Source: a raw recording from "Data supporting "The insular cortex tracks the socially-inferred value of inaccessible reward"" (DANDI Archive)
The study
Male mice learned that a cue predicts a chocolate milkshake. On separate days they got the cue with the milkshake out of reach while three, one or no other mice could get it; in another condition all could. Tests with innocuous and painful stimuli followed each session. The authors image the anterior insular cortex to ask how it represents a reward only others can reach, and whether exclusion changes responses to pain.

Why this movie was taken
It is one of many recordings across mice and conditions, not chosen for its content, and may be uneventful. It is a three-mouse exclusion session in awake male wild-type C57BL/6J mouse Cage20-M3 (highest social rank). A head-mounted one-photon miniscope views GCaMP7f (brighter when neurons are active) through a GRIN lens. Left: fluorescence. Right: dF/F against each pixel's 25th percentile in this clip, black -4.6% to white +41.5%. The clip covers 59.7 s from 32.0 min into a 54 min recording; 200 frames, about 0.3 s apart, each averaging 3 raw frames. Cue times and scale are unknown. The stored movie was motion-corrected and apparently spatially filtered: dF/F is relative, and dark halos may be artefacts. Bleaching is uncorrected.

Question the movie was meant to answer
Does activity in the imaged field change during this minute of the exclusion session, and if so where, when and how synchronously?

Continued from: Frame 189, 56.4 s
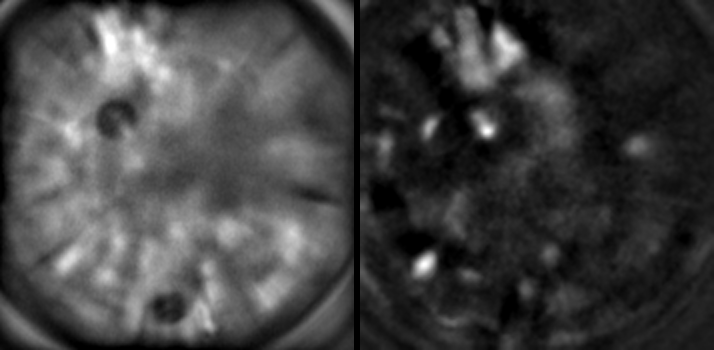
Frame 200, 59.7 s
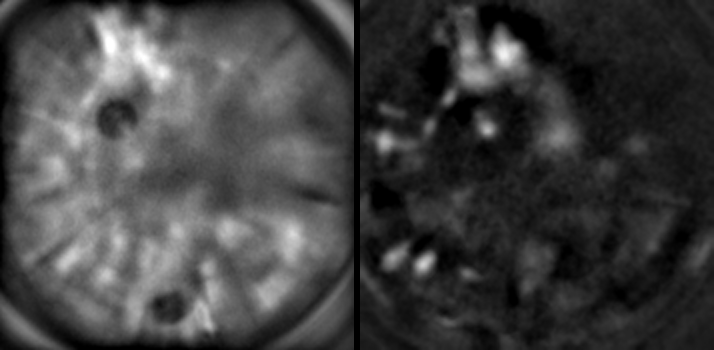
Several insular sources brighten around 58 s, the clearest being a rod-shaped one that switches on beside the deeper round shadow. It is absent at 57.6 s and then gains about half its raw brightness within 1.2 s, far more than the small tissue shift at this time could produce, so it probably marks fresh firing. It forms the bright bead of a fine strand between the far-margin cluster and the compact neuron. That neuron is dimming, and the stretch beside it does not brighten, so the strand is better read as aligned separate sources than as one process, and it does not establish a connection. A lateral source strengthens at the same time.

The source at the inner end of the elongated marginal one peaks around 57.0-57.6 s, then fades as the strong source's core climbs by 58.2 s, again suggesting selective drive. The arc's inner end brightens. Elsewhere, a soma-like source appears beside a long-active one from 58.5 s and strengthens, and the source across the quiet sector fades.

Over the minute, activity changes repeatedly through local, mostly staggered recruitment, with several sites firing two or three times. No burst spans the field, although the stored movie's filtering would hide a uniform rise. Without cue times, exclusion cannot be identified as the cause.

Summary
Anterior insular neurons process bodily, pain and social-emotional signals and project most strongly to the striatum (PMC7538160). When they fire, calcium entry brightens GCaMP7f. Over this minute the active population kept turning over, but several sites were recruited more than once. An elongated source at the far lens margin and its neighbour dominated the first seconds. Around 5 s several sources in one sector rose within about a second, then faded one by one. Other groups were recruited in staggered fashion at 16-18 s and 19-20 s, and diffuse signal, probably neuropil or out-of-focus cells, spread through mid-field by 30.6 s. The elongated marginal source fell silent, appearing as a dark oval at 37-45 s, then fired again from about 45 s. The cluster around it was active from 40 s to the end. A compact source beside the deeper round shadow fired near 5, 43 and 52 s, and one near the margin near 6, 20 and 46 s. Fades typically took 4-9 s to halve, far longer than GCaMP7f needs (about 0.3 s in fly neurons, PMC10060165). Recordings from the two tone-only sessions examined faded as slowly, so this is not specific to exclusion. The quiet sector stayed near baseline here and in another session of the same mouse, so it probably holds few focused, labelled neurons.

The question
The movie answers this partly. Activity clearly changes, and where and when are visible: the frames at 0.0, 18.0, 30.6, 45.9 and 59.7 s show largely different active sets, with the marginal cluster the main overlap in the last two. Synchrony is low. The busiest moments were near 5 s, 20 s and 53-55 s; even the second beginning at 5 s held no more onsets than independent cells could give by chance, although its recruits lay in one sector. No focal burst filled the field, but the stored movie keeps the frame mean almost constant, so a uniform rise would be invisible. Blurred sources, slow fades and filtering prevent cell counts or spike-level timing. A one-mouse exclusion recording of this mouse showed similar numbers of sources and onsets, and tone-only recordings from other mice turned over too. Without cue times or behaviour, the movie cannot show whether exclusion caused any change, or how pain responses changed.

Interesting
First, individual sites fired repeatedly at irregular intervals while their neighbours did not. This could mean that a stable set of cells is re-recruited by changing local input. I am fairly confident that the positions repeat, less so that each is one cell. Cell extraction from unfiltered data, aligned to cues and behavioural video, could test what recruits them. In related agranular insula, cells responding to social contact were intermingled rather than clustered (PMC7529241), so a spatial group here need not be a functional one.

Second, diffuse signal beside the quiet sector moved inward at 29-31 s and formed an arc again at 54-56 s. Neuropil or deeper cells may be recruited in turn, but blood volume or focus could contribute. My confidence is low to moderate; a calcium-independent reference channel and soma-targeted GCaMP would test it.

Third, the strong source near the margin seems to be at least two overlapping cells that alternate: one core fired near 21, 41 and 58 s, and another beside it near 30 and 55 s. This could reflect competition or separate inputs, or only two unrelated cells. Confidence is moderate; two-photon imaging would separate them, and electrophysiology could test whether the silent periods involve inhibition, which darkness below a cell's own baseline does not show.

